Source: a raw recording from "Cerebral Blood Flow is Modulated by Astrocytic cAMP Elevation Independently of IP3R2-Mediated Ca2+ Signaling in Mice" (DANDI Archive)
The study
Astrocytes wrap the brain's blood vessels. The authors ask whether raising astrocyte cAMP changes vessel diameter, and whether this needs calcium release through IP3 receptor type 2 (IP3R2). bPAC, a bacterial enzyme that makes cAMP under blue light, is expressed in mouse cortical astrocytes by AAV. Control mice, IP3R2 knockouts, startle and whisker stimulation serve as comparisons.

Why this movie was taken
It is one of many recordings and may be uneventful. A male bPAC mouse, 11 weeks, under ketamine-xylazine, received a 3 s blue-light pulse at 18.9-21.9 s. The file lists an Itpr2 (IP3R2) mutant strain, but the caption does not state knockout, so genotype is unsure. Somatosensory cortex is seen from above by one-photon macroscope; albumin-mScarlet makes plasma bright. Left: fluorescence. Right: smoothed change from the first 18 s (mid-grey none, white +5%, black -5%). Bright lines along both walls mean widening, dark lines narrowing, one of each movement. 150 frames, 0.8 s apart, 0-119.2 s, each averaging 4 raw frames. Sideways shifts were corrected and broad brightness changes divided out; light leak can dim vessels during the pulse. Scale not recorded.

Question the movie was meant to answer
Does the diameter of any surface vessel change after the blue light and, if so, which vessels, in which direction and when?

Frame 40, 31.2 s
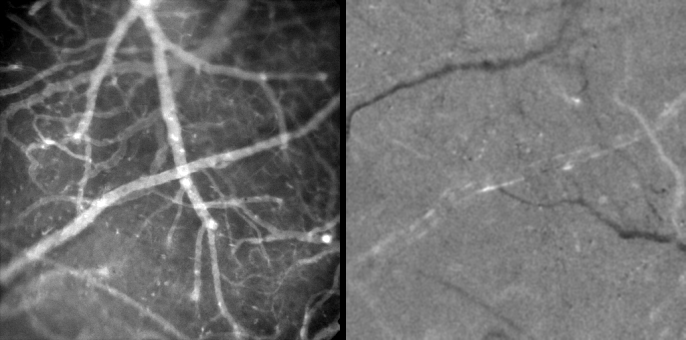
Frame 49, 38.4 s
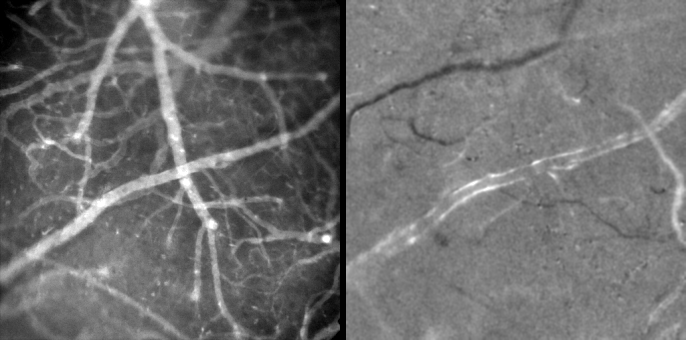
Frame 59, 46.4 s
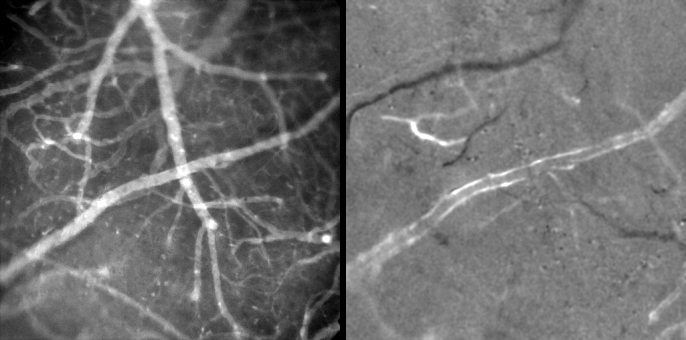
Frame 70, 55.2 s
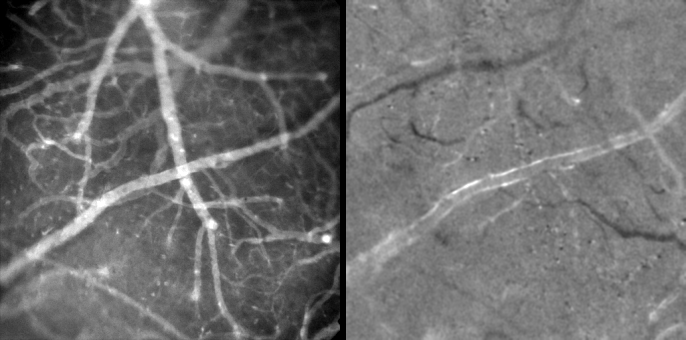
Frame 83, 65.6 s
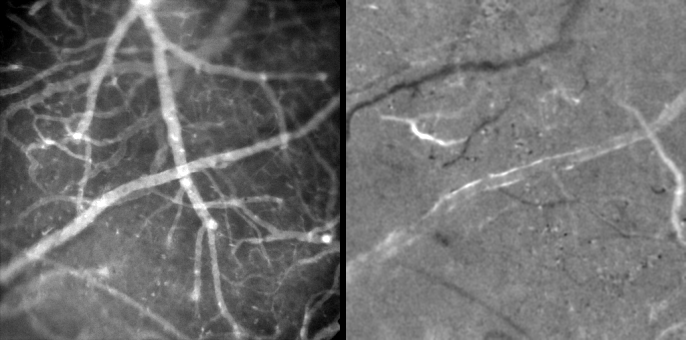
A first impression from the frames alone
Delayed, minute-long widening of one surface artery after the blue-light pulse. Seen: paired bright walls start faintly at about 28 s, rise steeply from about 32 s, stay through the mid-60s and nearly vanish by 90 s. The earlier notes' width measurement peaks near 8% against 1-2% wandering at other times. The signal lasts while venous slugs come and go, so passing plasma does not explain it. Inference: smooth muscle relaxes about 10-13 s after light onset, long enough for a multi-step relay from astrocyte cAMP. One trial cannot exclude a spontaneous slow dilation, and the same mouse reportedly shows a drift of about 5% in another recording.

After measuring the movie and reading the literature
Brain surface artery widens after blue light
In a mouse whose astrocytes carry a light-driven cAMP enzyme, one brain-surface vessel, probably an artery, widened by about 7% in the half-minute after a 3 s blue flash and then narrowed again; a delayed widening followed the flash in 5 of 5 such recordings from 4 subject ids, but no adequate control was available to show that cAMP, rather than the light itself, caused it.

What cannot be tested comes first. There is no no-light recording, no enzyme-free mouse with a clear artery under the same 3 s light, and no cAMP or calcium signal. The movie can show whether a vessel widened and when, not why.

Astrocytes line cortical arteries, and the study asks whether a burst of cAMP in them changes artery width. Here the long vessel crossing the branching tree widens: 25 of 25 usable stretches, both walls outward in 23 of 25, peaking at 7.2% near 49 s and half gone by about 69 s. Two other width measures give 5.2 and 7.0%. All 4 traced tree vessels stay flat, and injected stretches are recovered.

Could processing have made it? Averaging four raw frames blurs timing by 0.8 s, far below the 50 s event. Shift correction and division by broad brightness would affect tree and crossing vessel alike. The 2 min excerpt matters more: with 19 s before the pulse, slow drift cannot be judged well.

That weakens this trial on its own. The vessel was already drifting wider before light, and shifting its trace in time gives p = 0.12. Its repeat in the same mouse is weak (+1.9%) and ends in narrowing. The case for light rests on the group: 5 of 5 bPAC movies, 4 subject ids, step up after light, with half-rise at 7.5-15.5 s. Group p is 0.00005, also by subject, and at most 0.0006 without any one movie. Because arteries were picked after seeing the response, I repeated the test on all 23 traced vessels; it holds. Individually 3 of 5 movies reach p < 0.05. One probable vein also widens slowly.

Cause stays open. Blue light alone dilates arterioles in naive mice, also under ketamine-xylazine (PMC5290324). In the control movie 0 of 4 large vessels step by more than 1%, but several are slug-carrying veins. I put astrocyte cAMP at about 65%. The record does not resolve genotype, so nothing follows about IP3R2.

The record's title states that astrocytic cAMP modulates cerebral blood flow; the paper itself was not found. The nearest paper opened raised cortical flow with another light-driven cyclase in astrocytes (PMC12554215). What remains is a second-scale artery time course, which the source probably shows. Verdict: a sound observation, probably an ordinary example of the paper's main result.

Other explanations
1) Direct dilation of smooth muscle by blue light or heat. For: naive mice dilate to blue light, including under ketamine-xylazine, veins unaffected (PMC5290324); the control field has no clear large artery. Against: half-rise at 7.5-15.5 s and lasting tens of seconds seem slow, but no naive time course was measured here. About 25%.
2) Spontaneous slow dilation. For: pre-light drift, swings of up to 3.1% before light and 4.2% late in bPAC movies, this trial alone p = 0.12. Against: 5 of 5 movies step after light; group p = 0.00005. About 25% for this trial, under 10% for the group; it may add to the size.
3) Systemic pressure or arousal response to light. For: long stretches and several vessels widen together. No physiology recorded; cannot be tested. About 5%.
4) Focus, motion, brightness, passing plasma or processing. Against: 23 of 25 segments with both walls out, 4 of 4 tree vessels flat, three width definitions agree. For: a dark plasma slug does fake widening (control r1 up to +3.7% with centre -7.7%; slug vein in this movie +4 to 5% with centre -5.9%). The crossing vessel's centre instead brightens by 2.5%. Under 2%.

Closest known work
Nearest opened paper: PMC12554215 (opened): light-driven adenylyl cyclase DdPAC in mouse cortical astrocytes; cortical blood flow +1.5% in wild type (p = 0.07) and +3.5% in R6/1 mice, none in naive mice. Same idea; differs in 10 min red light, flow not diameter, no second-scale time course. Left as new against it: second-scale diameter course of a single surface artery after 1-3 s light, which the source paper probably already reports.
Vittani et al. 2024 (source; not found, not opened; title only).
PMC10487464 (opened): albumin-mScarlet macroscope, astrocyte Gq, awake; 10 s dilation, 14.5% versus 17.9% in controls. It shows controls can dilate to the same kind of light, though awake.
PMC5290324 (opened): blue light alone dilates arterioles, not veins, in naive mice; main rival.
PMC4468581 (opened): astrocyte ChR2 raises flow with 0.7 s onset; much faster.
PMC9780254 (abstract only): astrocyte calcium and late arteriole dilation.

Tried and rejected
- Segment near (222,157): baseline SD 12% from a side branch; excluded by a baseline-SD filter.
- Travelling wave: segment half-rise times scatter from 22 to 41 s without order.
- Early constriction: -2.0% at 29.6 s in the same-mouse movie, weak or absent in the other 4; not claimed.
- Pulse-length dose effect: same vessel 7.1% after 3 s and 3.0% after 1 s, one trial each; another mouse gave 6.4% after 1 s; not supported.
- Choosing one vessel per movie only by off-window variability: group p = 0.00005, but it picked the slug vein in this movie, whose width is confounded; not used as evidence.
- Control as a clean negative: binned width changes stay within -1.6 to +2.4% in the 4 large vessels, with smoothed excursions to 3.9% (B, 90 s); thin vessel d4 reaches about 4.6% near 78 s. Stump vessel A has a nominal p of 0.02 for a trivial 0.3% step. Several are slug-carrying veins; not decisive.
- Slug-carrying upper vessel (+4 to 5%): centre dims by 5.9%; not counted.

